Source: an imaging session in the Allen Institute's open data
# The neuron that seemed to crash, and seventeen cells that listen to their neighbours

A mouse earned water by raising the activity of one neuron in her motor cortex. She won 41 trials in a row, began to miss, and lost the last eight. The experimenter's note reads "nice start, neuron crashed".

The surrounding cells suggest a different account. The neuron was one member of a scattered group that fired together in long bursts. Those bursts stayed large but became rarer, and the whole patch of cortex returned to its resting state while trials were still running. Afterwards the neuron still fired strongly when driven with light.

The light also exposed something unexpected. Seventeen cells, 3% of the active population, received nine-tenths of the reliable excitation that spread to it from stimulated neurons. They may be inhibitory interneurons that pool local activity, and every one of them took part in the bursts.

## The circuit and the experiment

Layer 2/3 of motor cortex contains sparsely firing excitatory neurons, which connect to each other and to local inhibitory cells. Here 594 active cells, some possibly dendrites rather than cell bodies, were imaged 150 µm deep in primary motor cortex. The field measured about 0.9 by 0.45 mm. All distances assume half the logged scale, which would otherwise make cell bodies implausibly large. Activity is given as ΔF/F, the change in calcium fluorescence as a percentage of baseline.

The mouse's genes placed a calcium indicator and the light-gated channel ChRmine in glutamatergic neurons. She had also received a virus that puts a calcium indicator into neurons of all types. Inhibitory cells were therefore probably visible too, although nothing marked them.

In this session, listed as her fourth, one "conditioned neuron" controlled a water spout. After a tone, its fluorescence moved the spout towards her mouth, and she had ten seconds to bring it within reach. She won 58 of 76 trials in 12 minutes. Four minutes of rest were recorded on each side of the task. At the start and end of the session, 100 target cells were each driven about 20 times with 62 ms of light, one target every 0.6 seconds.

Mice are known to learn this task within minutes, with changes concentrated in few cells (Daie and colleagues, bioRxiv, 2026). In that published version, the neuron is chosen for responding weakly to the tone, and it must fall quiet after a reward before the next trial can start. The measurements below come from one session in one mouse, without records of body movement or pupil size.

## 1. The neuron traded brief flickers for long bursts

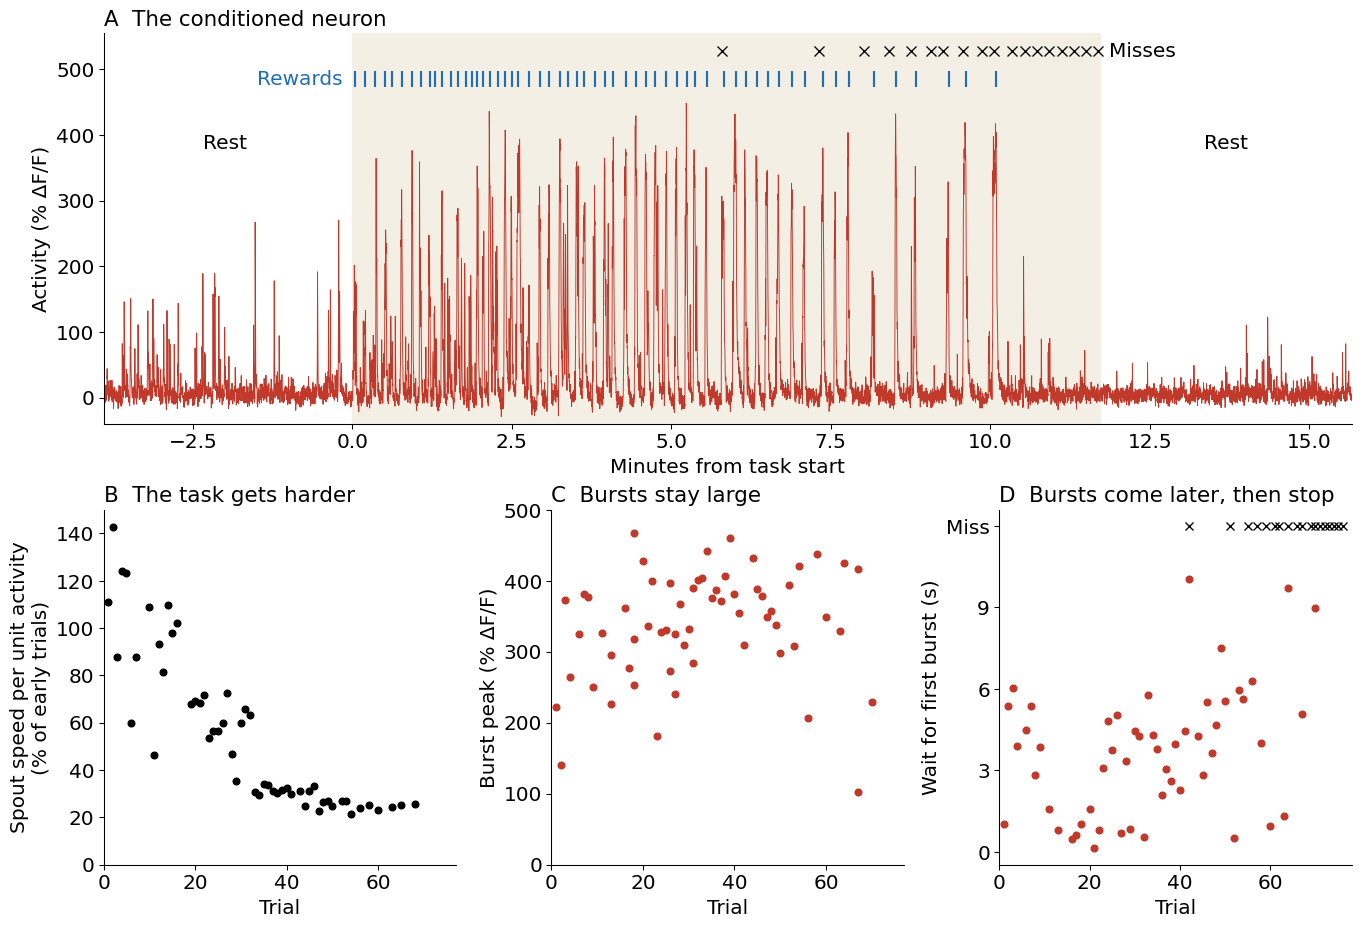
At rest the conditioned neuron gave about ten events a minute, nearly all shorter than a second. In the task it produced bursts, meaning stretches above 50% ΔF/F that lasted at least a second. There were two in the rest before, 60 during the task and none in the rest after.

Its mean activity rose from 14% at rest to 44% in the first ten trials and 88% in trials 31–40. No other cell gained as much between those two sets of trials. The typical burst lengthened from 1.8 to about 3.3 seconds, while brief events fell from 18 to 4 a minute.

Meanwhile the task became harder. The spout followed the neuron with a lag of 0.7 seconds, but the speed bought by a given fluorescence dropped near trial 20, at trial 33 and again near trial 47, ending four to five times lower. The experimenter presumably raised the demand. The neuron's trace and these settings, inferred from the spout's movements, account for the outcome of all 76 trials.

Early success was thus cheap. Resting activity alone would have won about 60% of trials at the first setting, and at most 2% at the hardest. Rising demand probably favoured sustained firing over flickers, although much of the growth in mean activity came before the first cut.

## 2. It grew within a pattern present from the first trials

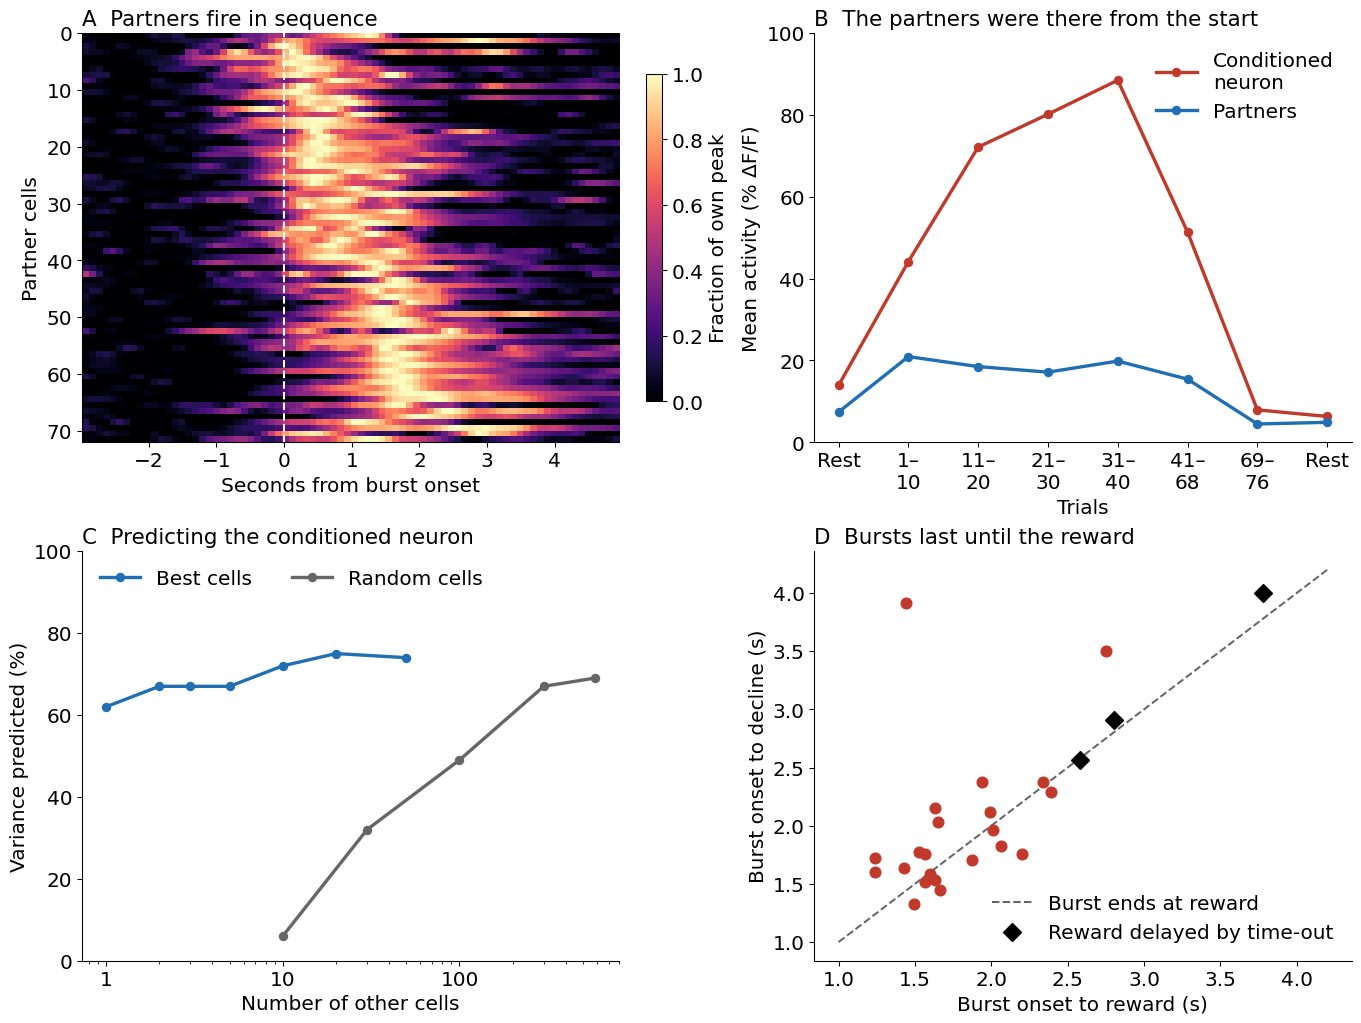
Of the 593 other cells, 72 (12%) rose reliably by at least 10% ΔF/F during the bursts, where chance would give about one. Among the clearest cell bodies the share was about a quarter. These partners were not especially close to the conditioned neuron. Their median distance from it was 305 µm, against 290 µm for other cells. They peaked in a repeatable order spread over about 2.4 seconds, and the late ones may simply have been responding to the spout, the reward or licking.

The conditioned neuron did not start the event. Thirty-eight cells, most of them partners, were already rising before it fired. Early risers picked from half the bursts led it by about a second in the other half, and were up beforehand in 43 of 48 bursts.

The partners were at full average strength from the outset: 7% at rest, 21% in the first ten trials and 20% in trials 31–40. Cells picked only from later trials showed the same thing. The group did sharpen, gaining about a third around the spout's arrival. The conditioned neuron more than doubled there, and so did about a fifth of its partners.

Its correlation with the group went from 0.00 at rest to 0.53 in the first ten trials and 0.89 in trials 31–40. In the final rest it was 0.09. The partners were barely correlated with each other at rest either, so the group itself came together in the task. The conditioned neuron was an ordinary member in the first trials and then became one of the most tightly coupled.

The signal was highly redundant. One cell 330 µm away, whose own mean activity more than doubled over the first 40 trials, predicted 62% of the conditioned neuron's variance in held-out stretches of the task. The best ten cells predicted 72%, whereas 100 random cells managed 49%.

Tissue motion is unlikely to explain the partners. Only 2 of 137 bright but nearly silent patches rose as much, and most partners remained after the fluctuations shared by those patches were discounted. The patches did predict 30% of the neuron's variance, however, so the mouse may well have moved with each burst.

My guess is that she brought a practised action to the session and adjusted it until it drove this particular cell well. Learning would then consist largely of strengthening part of an existing pattern, with the conditioned neuron gaining most.

## 3. Most bursts began long after the tone and ended near the reward

The start of a trial barely registered in this cortex. Only about 1% of cells rose reliably by 10% in its first second, and the conditioned neuron was not among them. The wait for a burst varied widely, which suggests that the mouse timed most of them herself. Its median was 4.2 seconds in the first ten trials and just 0.8 seconds in trials 11–22. It then lengthened to 3.5 seconds in trials 23–32 and 5.5 seconds in trials 42–54.

The end of a burst was much more predictable. From trial 33 onwards, 22 of 25 rewarded bursts began their final decline within half a second of the reward.

A fixed duration fits most of these bursts equally well, but three accidents argue against it. Three bursts began just as a trial ran out, so the reward was postponed into the next trial. The neuron stayed high for 2.6, 2.9 and 4.0 seconds, against a usual 1.8, and each time it declined within about 0.2 seconds of the reward. During the longest, the mouse licked five times in vain about two seconds before the water came, and the neuron stayed high throughout.

The cell does not hold such a plateau after a brief push. A light pulse drove it to a similar peak, and that signal halved within about 0.4 seconds. Task bursts therefore probably reflect continuing input, which is withdrawn when she gets the water rather than when she starts to lick. Three cases make this suggestive rather than settled.

## 4. Most cells grew quieter during the task

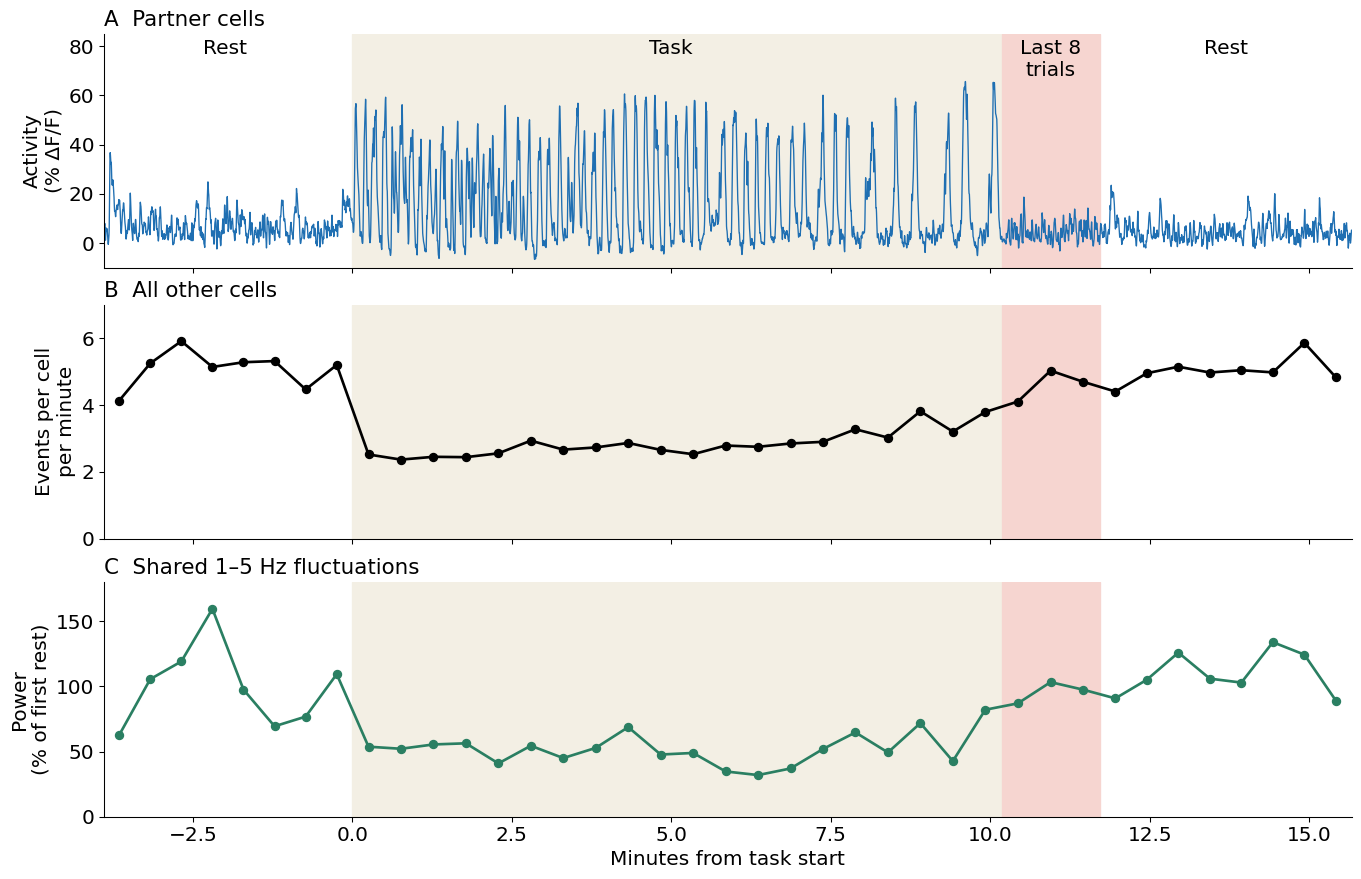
While the partners and early risers became active, the remaining 514 cells halved their rate of calcium events, from 5.1 a minute at rest to 2.6 in the first 40 trials. The drop was complete within the first half minute. Three-quarters of these cells were less active than in both rest periods. Their rate returned to 5.0 afterwards, which rules out simple fading of the indicator.

The quiet was not confined to bursts, since the rate between them was only 3.0 a minute. Fluctuations at 1–5 Hz shared across the neuropil, the mesh of fibres between cell bodies, also fell to about half their resting power.

A similar split is known from deeper motor cortex. When a mouse starts moving, slow voltage swings shrink and many neurons fire less, while a subset gains excitation that depends on thalamus and noradrenaline (Schiemann and colleagues, Cell Reports, 2015). Movement or arousal may have done the same here, removing the slow swings that make resting cells fire and leaving the task group standing out.

## 5. The crash involved the whole network

The conditioned neuron's bursts did not fade gradually. Its last rewarded burst peaked above 400% and was among the longest of the session. What failed was the starting of bursts. Fourteen of the 18 misses contained none, three contained a full burst that came too late, and one contained a weak one. Even the original, easy spout setting would have rescued at most two misses.

In the last eight trials the partners stopped as well, falling to about 5% mean activity. So did the early risers, which normally fired before the neuron or the spout had moved. The other cells, whose rate had been creeping up since misses became frequent, reached 4.6 events a minute, and the 1–5 Hz fluctuations regained about their resting power. The cortex looked like resting cortex a minute and a half before the task ended.

The neuron itself remained excitable. It answered all 21 light pulses after the task, averaging 279% against 331% before. Its spontaneous events, about five a minute, were no rarer in the second stimulation period than in the first.

Some evidence does point to a change in the cell. Its light response fell more than that of nine in ten well-driven targets, and its baseline dimmed by about a fifth. It was also quieter in the rest just after the task, at 3 events a minute instead of 10. Mild fatigue or a small shift of focus could produce this, but neither would readily silence 72 scattered partners while the other cells recovered.

My best guess is that the mouse stopped trying as each reward came to cost more. Plain satiety fits less well, because up to her last reward she still licked within about a tenth of a second of the spout's arrival. The first two misses also came while the cortex was still in its task state, and background activity early in a trial did not clearly predict a miss. After that, misses and resting activity increased together, so it is unclear which led.

## 6. Seventeen cells collect most of the local excitation

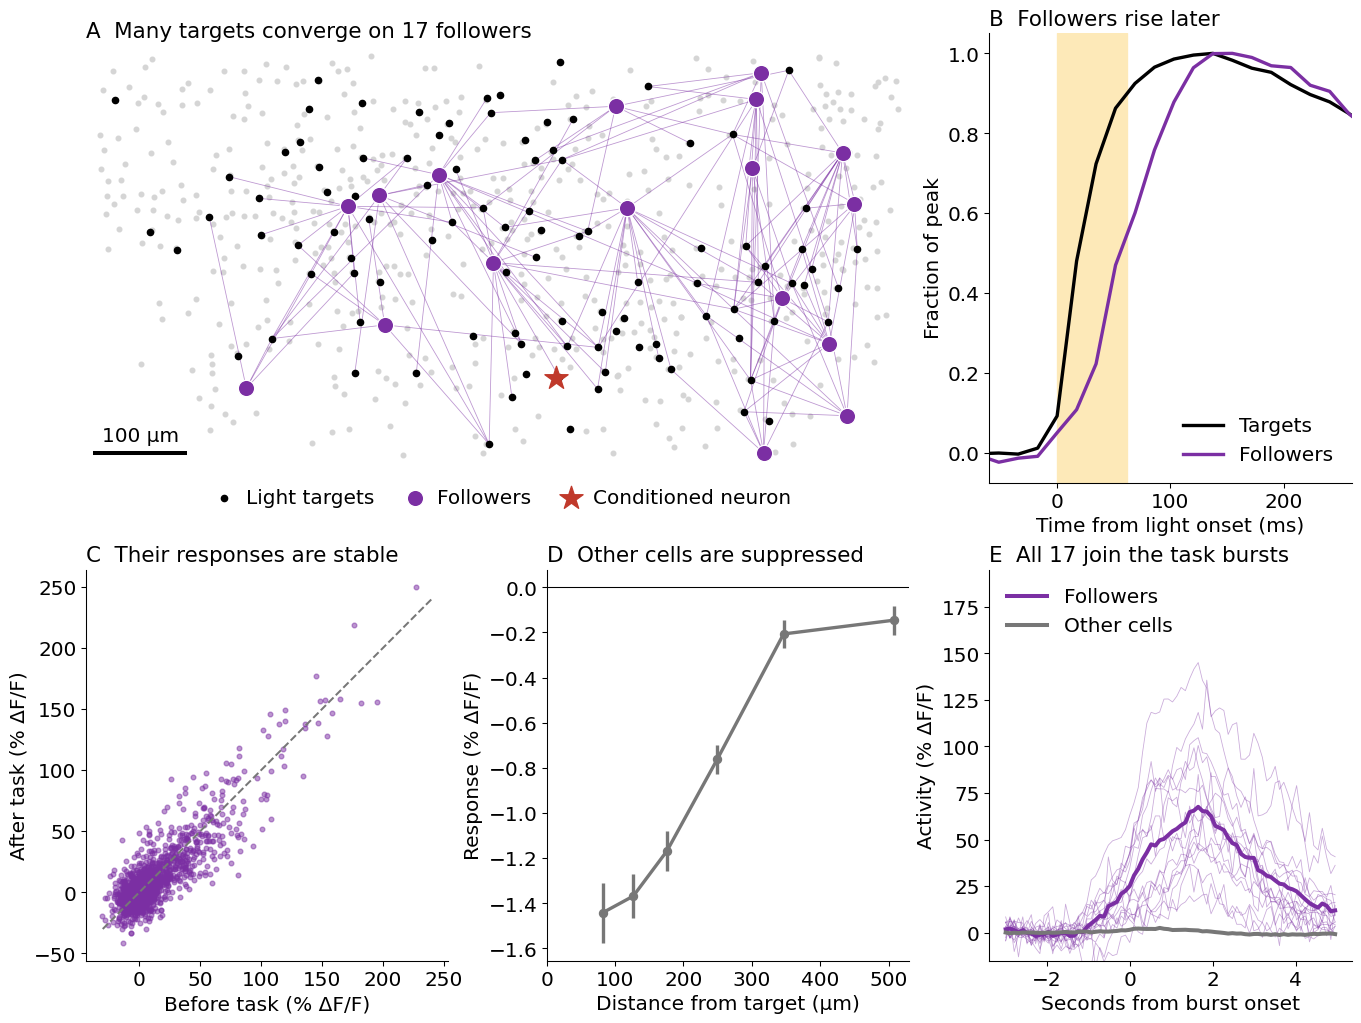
Light drove 91 of the 100 targets above 50% ΔF/F, with a median near 250%. It typically also recruited one or two immediate neighbours, so each target is best regarded as a tiny cluster.

Farther than 50 µm away, excitation was rare. Of 57,872 pairings of a target and a cell, 174 gave a clear response both before and after the task. Shuffled trials gave about one. Of these links, 156 ended on just 17 cells, which I call followers. That count is a minimum, since looser criteria and fainter cells add up to about ten more.

Each follower answered between 4 and 17 different targets, at a median distance of 145 µm and with a median response of 59%. Between 50 and 200 µm, a follower answered 28% of targets. For all other cells the figure was 0.07%.

Followers rose late. They reached half their peak about 56 ms after light onset, against 19 ms for targets and 29 ms for weakly lit neighbours with responses of similar size. The delay suggests synaptic input that builds over several spikes, although slower calcium signals in these cells could contribute.

Somatostatin interneurons are known to work this way. Their inputs from excitatory cells strengthen during a spike train, so one bursting neuron can recruit them and thereby inhibit its neighbours (summarised by Jouhanneau and colleagues, Nature Communications, 2018). The followers may be such cells, but that identity is a guess. In visual cortex, Kwan and Dan found in 2012 that one bursting neuron recruited about 30% of nearby somatostatin cells and under 2% of pyramidal cells. A later study, which reviews that result, found no followers among its labelled interneurons (Meyer and colleagues, Frontiers in Neural Circuits, 2018).

Three results here also call for caution. One follower was itself a target and responded at once, so it may carry the channel meant for excitatory cells. Linked pairs were no more correlated at rest than unlinked pairs, and more strongly driven targets did not recruit more followers. Resting spikes may be too sparse to engage these synapses. Alternatively, the true source may be an unseen cell above or below the target, and direct lighting of a follower's dendrites is not excluded.

## 7. Every follower joined the bursts, and other cells were held down

The followers were identified by their responses to light, outside the task. Yet all 17 were partners of the conditioned neuron. Only 10% of other cells were partners, and the share was similar among cells matched to the followers for brightness, noise and position.

Followers made up nearly a quarter of the partner group and were among its strongest members, rising by a median 45% during bursts against 24% for the others. The conditioned neuron itself drove one follower strongly, about 150 µm away, and two others more weakly. The strongly driven follower had the largest burst response of the 17.

For ordinary cells, a neighbour's firing meant slight suppression. Cells 60–200 µm from a target dimmed by 1.3% on average, and the effect was negative for 98 of 100 targets. Beyond 300 µm it shrank to about 0.2%. This is about the range over which followers were recruited. Targets that recruited followers more strongly also suppressed more (correlation 0.35), but that relation was no longer reliable once target position and strength were allowed for.

A cell that pools many neighbours should be swept into any large local event. That would explain why none of the 17 stayed out, though movement or arousal could also recruit them. If followers are inhibitory, part of what looks like a task ensemble is really the circuit's brake on that ensemble. They are unlikely to explain the whole task-long quiet, which persisted between bursts.

## 8. The task left no detectable mark on local influence

Although the conditioned neuron became tightly coupled to its partners, the map of influence hardly changed. Follower responses before and after the task correlated at 0.87 across 1,668 pairings. The median link measured 50–60% both times, and any weakening was close to the drop of about a tenth in the targets' own responses. The conditioned neuron drove its main follower by 85% before and 75% after, a difference within trial-to-trial noise.

No distant target reliably excited the conditioned neuron. The 18 targets that drove its partners or early risers changed it by 0.1 ± 1.7% before the task and −1.5 ± 1.2% after (mean and standard error). Followers aside, driving one member of the group suppressed the others by about 1%. Driving the conditioned neuron never set off the group's burst.

A few partners are thus not enough to ignite the rest outside the task. The bursts may instead come from a common input, perhaps from thalamus or other cortical areas. These results do not exclude local plasticity. Daie and colleagues found learning-related changes in connectivity by driving ten cells at a time across many sessions. Here the stimuli were smaller, and the second map was made after the mouse had stopped working. Weak connections, and those that matter only in the task state, would have been missed.

## What this session suggests

In this mouse, control of one neuron came with a change of state across the whole imaged field and with a burst, apparently self-timed, in about an eighth of its active cells. Within minutes the rewarded cell grew more than any other member of that burst. A few highly connected cells, plausibly inhibitory, accompanied it. When the bursts stopped, the one cell being watched appeared to fail, although it could still fire. Marking interneuron types and filming the mouse would test the two main guesses: what the followers are, and whether she gave up.

